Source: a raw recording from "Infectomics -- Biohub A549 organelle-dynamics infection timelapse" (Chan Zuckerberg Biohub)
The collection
Live A549 human lung adenocarcinoma cells carrying fluorescent reporters are filmed on Mantis, a combined label-free and light-sheet microscope, to follow organelles over time with and without virus. With this marker the archive lists 6 uninfected fields and 30 dengue fields. Some other wells have doubtful labels or may have had an unrecorded treatment.
This movie: one field of well D3, labelled dengue virus, MOI 5. Left panel, fluorescence: green is SEC61B (endoplasmic reticulum); magenta is pAL40, a viral infection reporter. From general knowledge, not the record, such sensors are anchored in the endoplasmic reticulum and move into the nucleus once the viral protease cuts them. Right panel: label-free phase of the same field, one plane. 67 frames, 30 min apart, 3 to 36 h after infection (taking the archive's time as that of the first frame); 0.227 µm per pixel. Fluorescence is a projection that may miss part of the cells' depth, shown at gamma 0.7 with fixed contrast; the brightest parts can saturate. Bleaching, drift and focus are uncorrected. The field was not chosen for what it shows.

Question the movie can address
Do the endoplasmic reticulum, the reporter's location and the cells' shape change over these hours, and if so when and in which cells?

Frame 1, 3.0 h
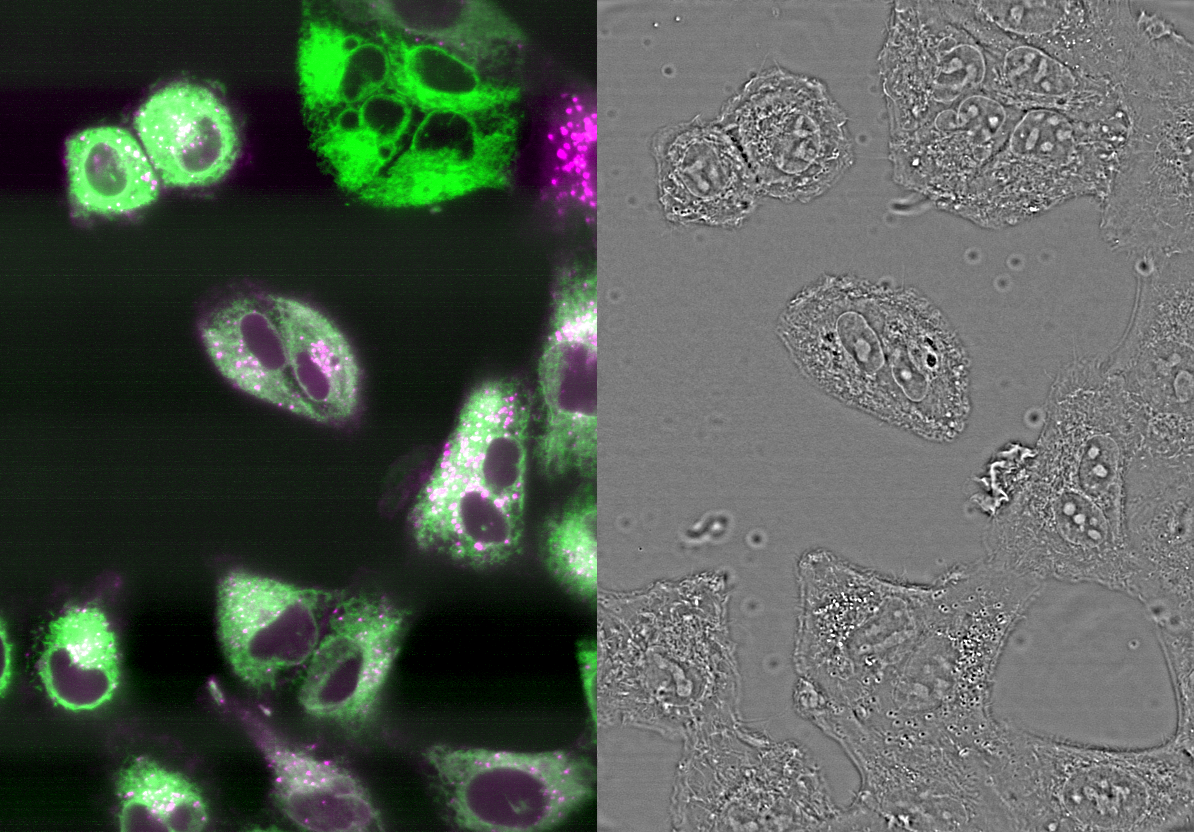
These A549 lung epithelial cells carry two reporters that follow the organelle dengue depends on. SEC61B, a tail-anchored subunit of the protein-translocation channel, marks the endoplasmic reticulum (ER), including the nuclear envelope. In other work, dengue RNA is translated at the ER, the NS2B-NS3 protease helps cut the polyprotein, and the virus folds ER membrane into replication compartments. If pAL40 works as such sensors usually do, protease cleavage would free it to enter the nucleus, so the movie probes when that happens and whether ER and cell shape change with it.

At 3 h no cell shows clear sign of productive infection. pAL40 is mainly cytoplasmic, overlapping the ER and collecting in bright puncta, perhaps lysosomes or aggregates of overexpressed reporter; nuclei hold only a weak, even haze, a baseline against which to judge later entry. SEC61B forms continuous networks and smooth nuclear rims. Expression varies: the upper cluster is rich in SEC61B with little visible pAL40, so it could hide infection, and its small extra SEC61B-rimmed compartments are probably micronuclei or nuclear lobes. Most cells are spread and attached with distinct nucleoli; the upper-left pair is more compact, possibly after division. One lower cell is packed with granules, perhaps lipid droplets.

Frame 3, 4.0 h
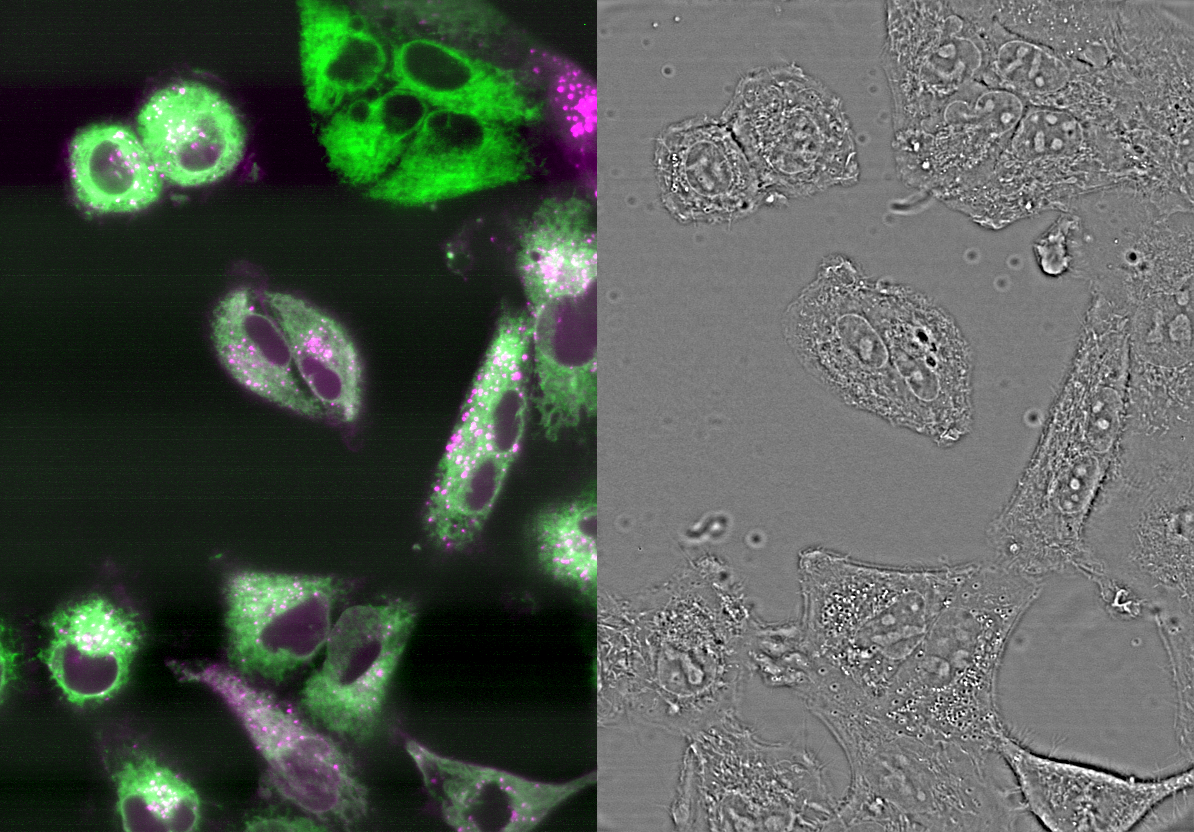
The cells are remodelling their adhesions and polarity, with no sign yet of viral protease activity: pAL40 stays in the cytoplasm and puncta, and the clearly outlined nuclei keep their weak baseline haze. The narrow lower cell, whose nucleus is nearly as bright as its cytoplasm, looked much the same at 3 h, so it shows no new entry.

The puncta-rich pair of nuclei on the right now lies in a long spindle. This cell, or closely joined pair, withdrew its ruffling side and extended along its neighbours, probably by shifting Rac-driven protrusion while myosin pulled in the rear. Its pAL40 puncta separate more clearly from SEC61B, favouring vesicles or aggregates distinct from the ER network.

The lower-right cell is probably entering mitosis. It was still spread at 3.5 h; by 4.0 h it has contracted into tapered arms held by fine retraction fibres, its smooth SEC61B nuclear rim has given way to a small, irregular ER-poor space, and the faint pAL40 haze inside has fallen by about half, as expected if a soluble trace escapes when the envelope opens. Adhesion release during migration alone would not explain these nuclear changes, although the field edge hides part of the cell.

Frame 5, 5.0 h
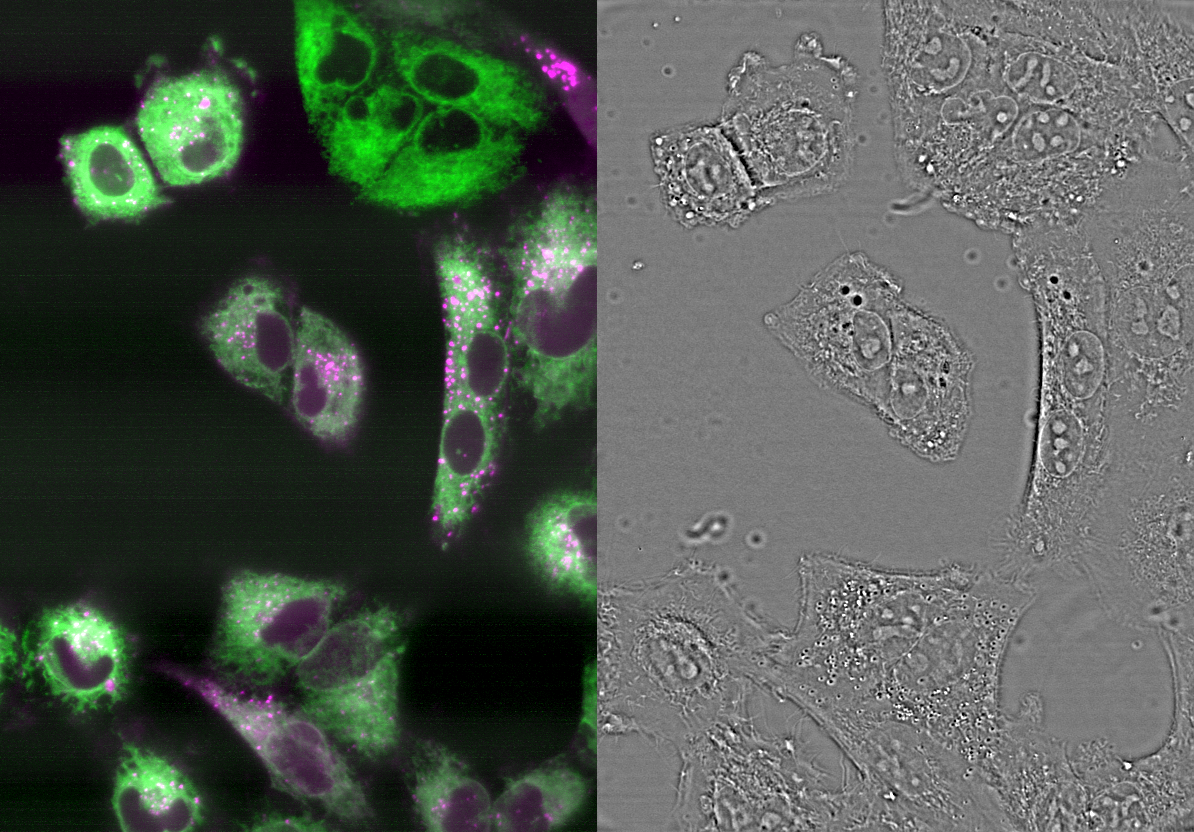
The cells are still migrating and re-spreading, and one has divided, with no sign of viral protease activity: nuclear pAL40 stays a weak haze beside cytoplasmic puncta. The strongly pAL40-positive cell at the upper-right edge shows a brighter even haze, but it is cut by the field edge and may simply express more reporter.

The spindle extended along its neighbours until it spanned the gap to the upper cluster. Its free side is now straight and sharply bounded, probably an actomyosin-tensioned edge, and its two nuclei look rounder, as if less compressed.

The contracted lower-right cell completed mitosis. At 4.5 h two mirror-image halves met at a phase-bright neck, probably the midbody bridge, with pAL40 puncta crowded around irregular ER-poor spaces. By 5.0 h the daughters had re-spread side by side with round, SEC61B-rimmed nuclei. These hold only the baseline haze, so rebuilding the envelope did not by itself load the mostly uncleaved reporter.

The larger cell of the upper-left pair pushes out blebs or ruffles as its contact straightens. The left cell of the central pair gained round, SEC61B-free vacuoles near its protruding edge, perhaps macropinosomes.

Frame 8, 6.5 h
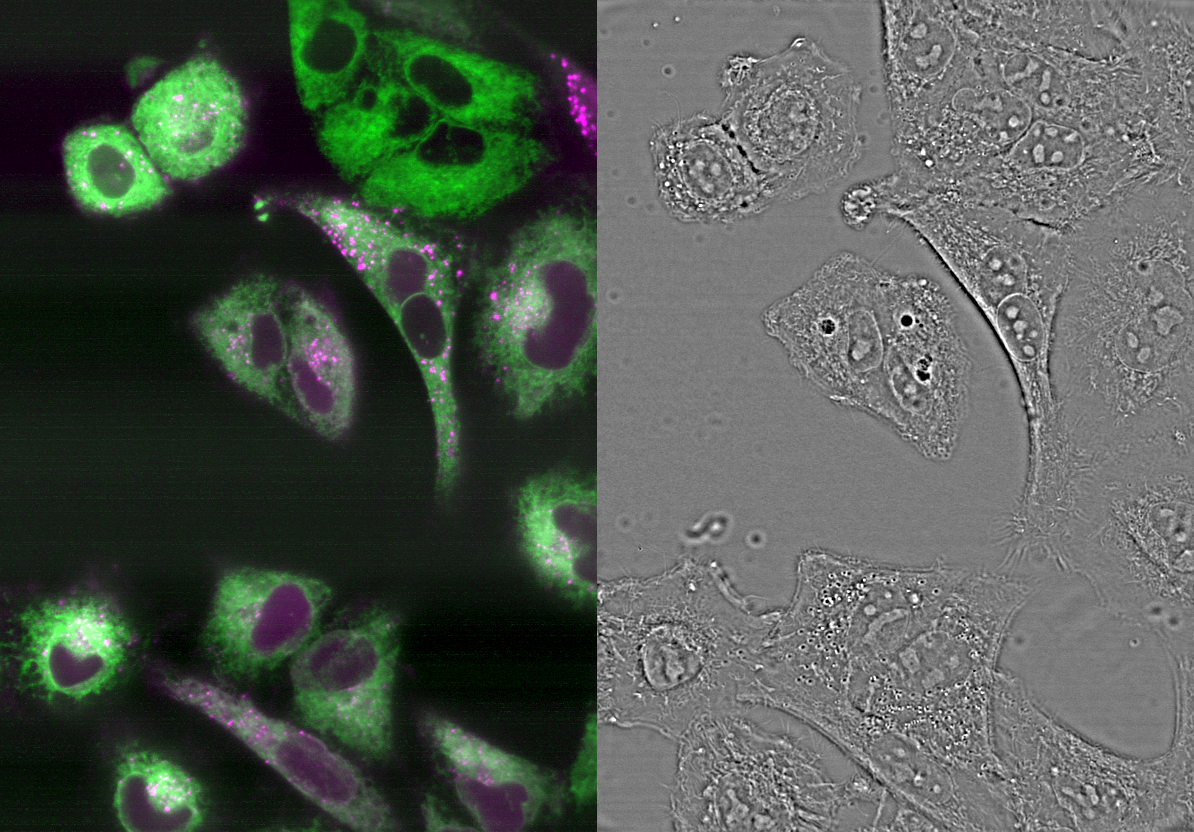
The puncta-rich spindle has polarised and is migrating along the border of the upper cluster. Its front swings beneath those cells and ends in a knobbly, bleb-like tip containing SEC61B-bright fragments, while its rear thins into a tail with fine retraction fibres. The concave free edge suggests actomyosin tension between adhesions. Its two nuclei slid together until their envelopes touched, with no SEC61B gap between them, so this is probably one binucleate cell; its pAL40 stays in puncta.

The right cell of the central pair enlarged its vacuoles: small phase-dark bodies beside its nucleus, present since 3 h, swelled into SEC61B-free vacuoles by 5.5 h. It ruffled strongly at 6.0 h, and a large round vacuole lay close to that ruffling edge by 6.5 h. This strengthens the macropinosome reading, although it does not indicate infection, since cultured cells also do this without virus.

One nucleus in the granule-rich lower pair has a modestly stronger pAL40 haze than at 5.0 h. Protease release is possible, but less overlying cytoplasm or a focus change could explain it, so a sustained rise is needed. Elsewhere nuclei stay near baseline, and ER networks and rims remain intact.

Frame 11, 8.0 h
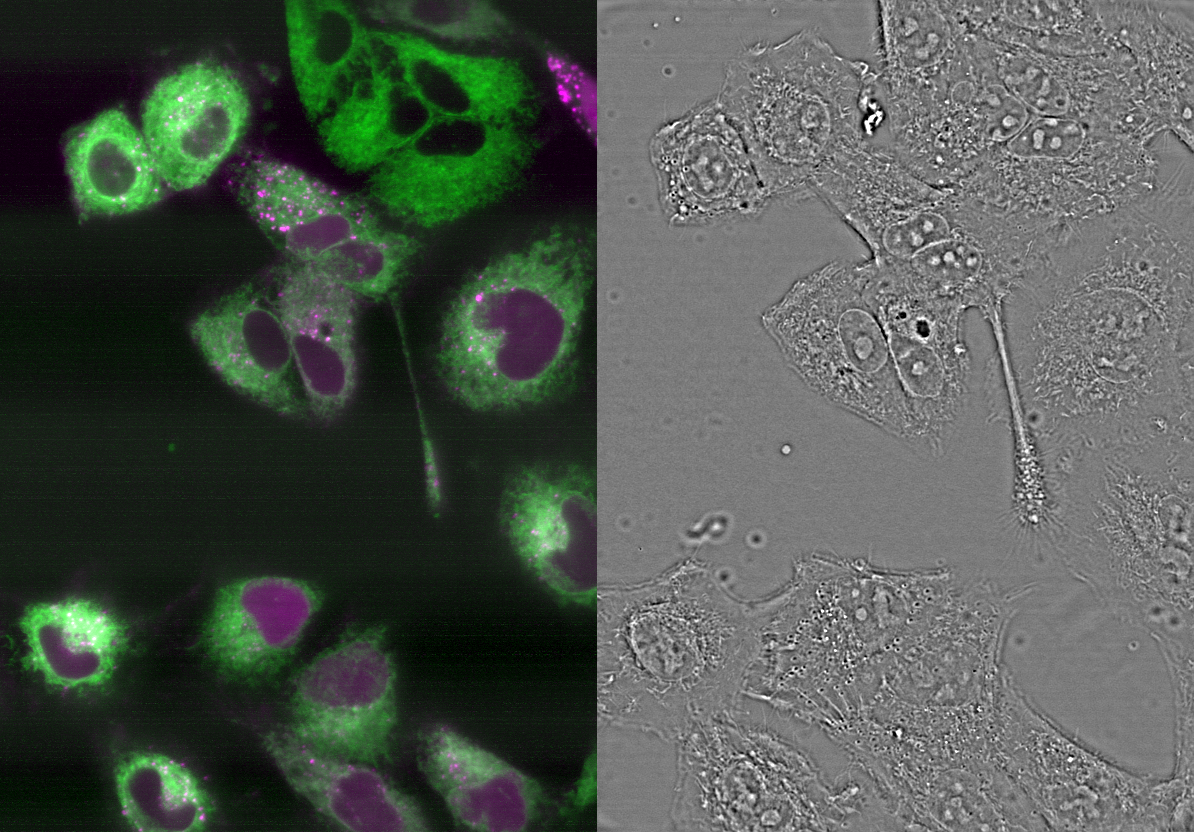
The binucleate spindle cell is moving its body forward faster than it can release its rear. Its front reached the upper-left pair by 7.0 h and broadened, while both nuclei advanced and turned across the cell. By 7.5 h the rear had thinned to a tether ending in a granular foot with retraction fibres, so forward traction and rear contraction are probably working against adhesions that have not yet disassembled. SEC61B extends down the tether into the foot. The narrow lower cell did release, pulling in its long tail between 7.5 and 8.0 h.

The upper nucleus of the granule-rich pair has kept gaining pAL40, nearly doubling since 6.5 h while its cytoplasmic reporter did not rise. This sustained gain weakens the focus explanation and makes it the best candidate for protease-driven entry. In infected U2OS cells a similar ER-anchored sensor began entering nuclei at about 8 h (PMC9640912), so the timing is plausible, although a thicker nucleus could contribute. Its ER shows no obvious disruption.

In the central pair, the left cell's vacuoles have largely gone while a large one persists in the right cell, consistent with macropinosome turnover.

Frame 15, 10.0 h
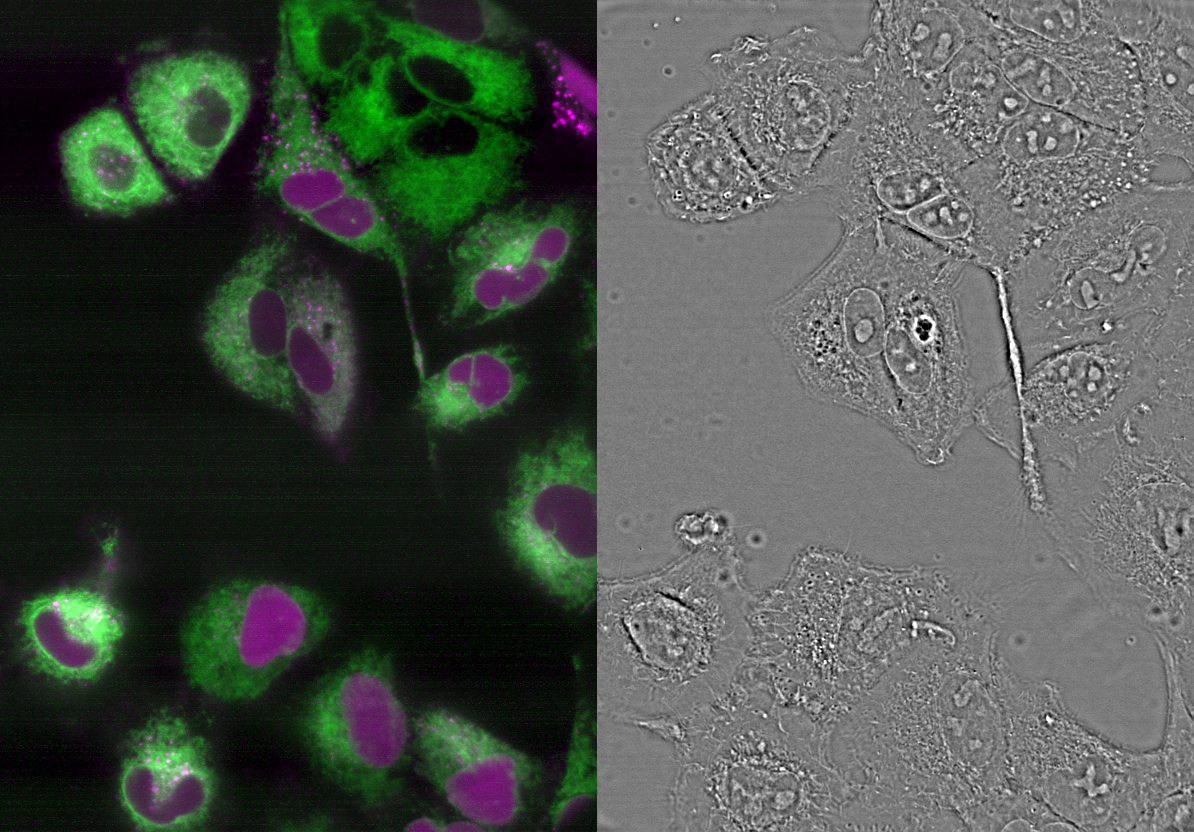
The large cell with the indented nucleus completed mitosis within about an hour. It was flat at 8.0 h; by 8.5 h it had rounded up and lost its smooth SEC61B nuclear rim around an irregular, ER-free chromosome region. Two daughters were separate by 9.0 h, with small nuclear compartments that then enlarged as the cells re-spread. Their lobed nuclei, one crossed by a SEC61B-lined partition, suggest uneven chromatin regrouping or incomplete nuclear fusion.

pAL40 is now accumulating in more nuclei. Both nuclei of the binucleate spindle cell have brightened gradually since about 7.5 h as its puncta dim, and the second nucleus of the granule-rich pair joins the first. A lower-right nucleus, probably a daughter of the 4–4.5 h division, fills between 9.0 and 10.0 h, long after its envelope closed. The central pair and upper cluster stay low, which argues against a field-wide imaging shift. Protease cleavage fits, though only an uninfected control could exclude slow leakage or basal cleavage. In the new daughters, nuclear reassembly could trap reporter, but their signal keeps rising after the rims close.

The spindle's tether persists, but SEC61B has largely withdrawn from its foot, probably an early step in rear retraction.

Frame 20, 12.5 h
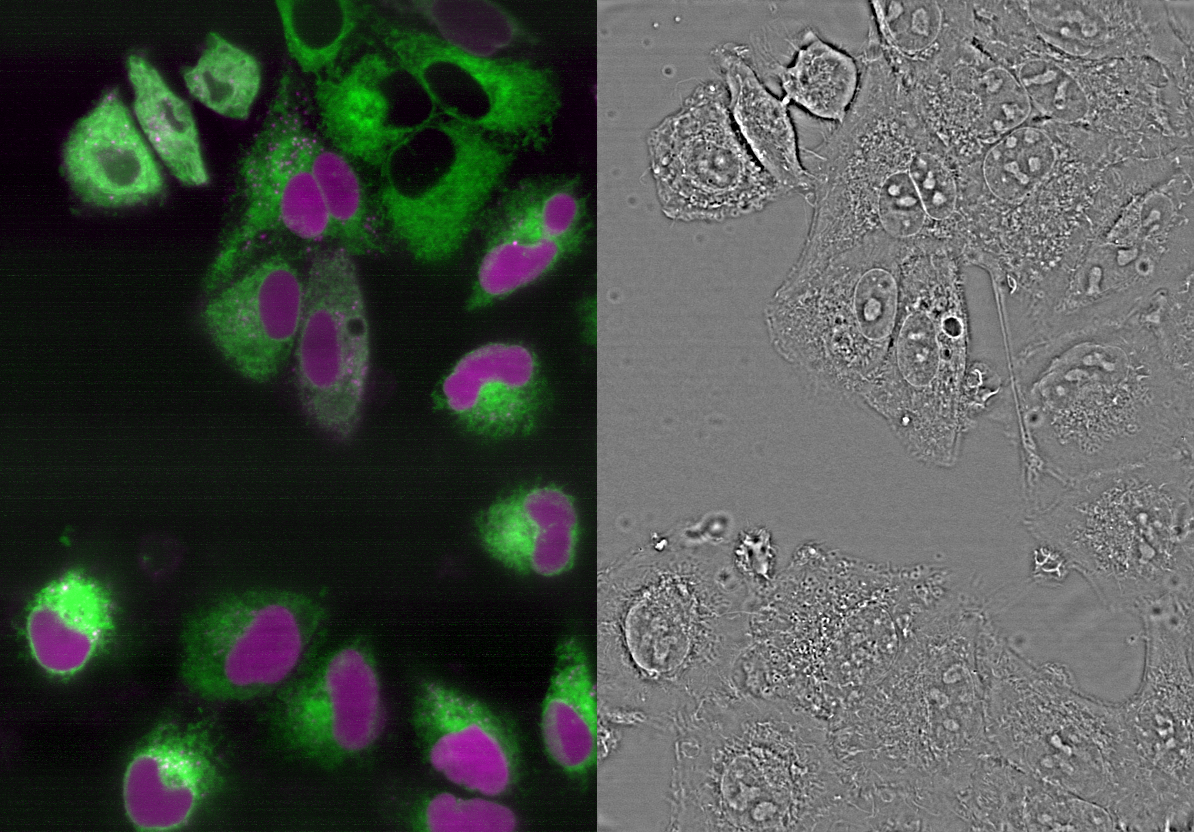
PAL40 is now accumulating in the nuclei of most reporter-positive cells, including the central pair, which was low at 10.0 h and rises gradually without dividing. Trapping during nuclear reassembly therefore cannot explain every gain. Protease cleavage fits, though basal leakage is still possible. The upper cluster remains dark but has little visible reporter.

Two more cells divided, so the cell cycle is still running. The right-edge cell lost its nuclear outline by 11.0 h and rounded by 11.5 h; a probable daughter at 12.0 h has a lobed nucleus richer in pAL40. The upper-left pair's larger cell rounded at 12.0 h and had split by 12.5 h, yet its daughters' nuclei stay pAL40-poor, so mitosis alone does not load them.

The partition in an earlier daughter disappeared by 10.5 h, so it was a transient fold or incomplete fusion.

In several cells SEC61B now concentrates in a cap beside an indented nucleus. Dengue replication compartments could cause this, but so could ER crowding around the centrosome, especially after division.

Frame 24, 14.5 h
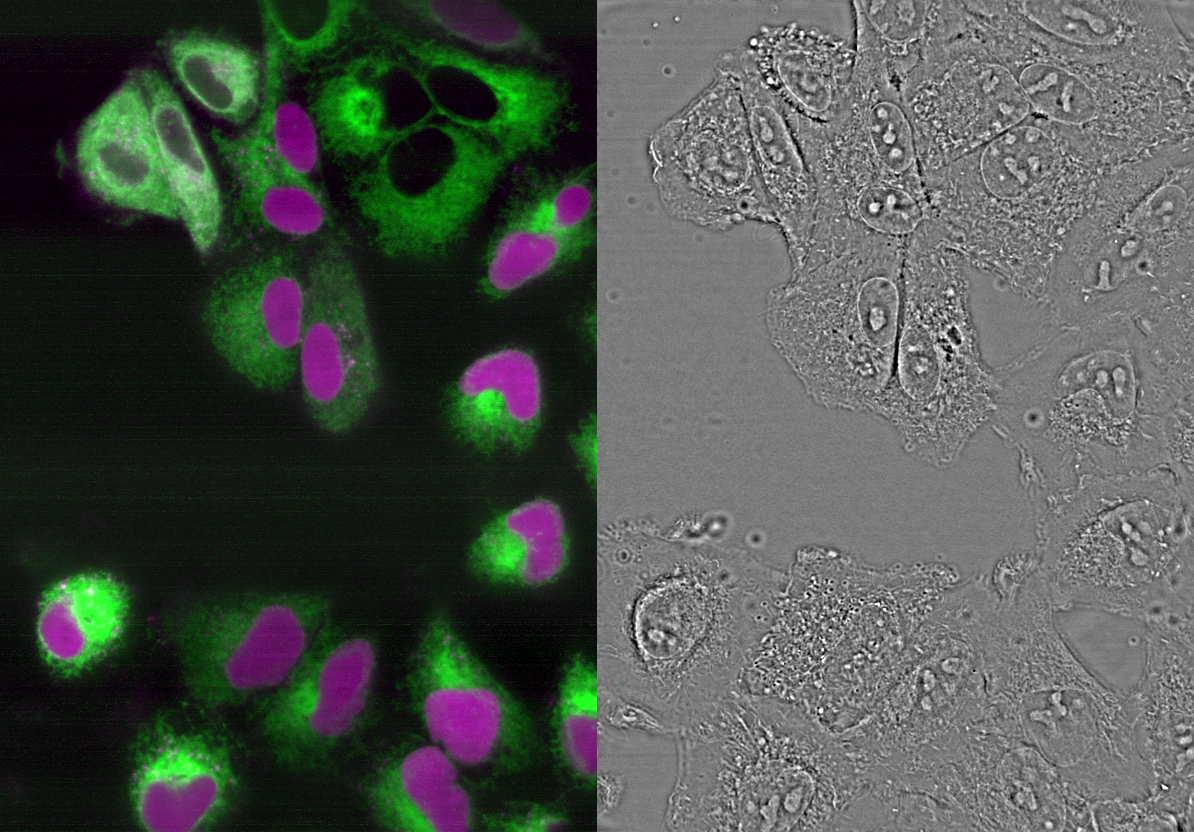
The central pair is now moving pAL40 from cytoplasm to nucleus. Both nuclei brighten gradually without division while the right cell's cytoplasmic haze fades, which looks more like release and import of existing reporter than higher expression. The upper-left trio is a useful contrast: its cytoplasm is rich in pAL40, yet all three nuclei stay reporter-poor, even in the daughters whose nuclei enlarged and smoothed as they re-spread. Entry is therefore not automatic in reporter-rich cells, strengthening the case for protease cleavage, with this trio probably uninfected or lagging.

SEC61B has condensed into a compact focus inside the cleft of the kidney-shaped nucleus, and the lower-left cell's ER cap persists beside its nucleus. A similar ring appears in one upper-cluster cell with no visible reporter, so viral remodelling and ER gathering around the centrosome both remain possible.

The binucleate cell's tether thinned by 13.5 h and had detached by 14.0 h, leaving a remnant on the substrate. Its nuclei turned end to end and separated within continuous ER.

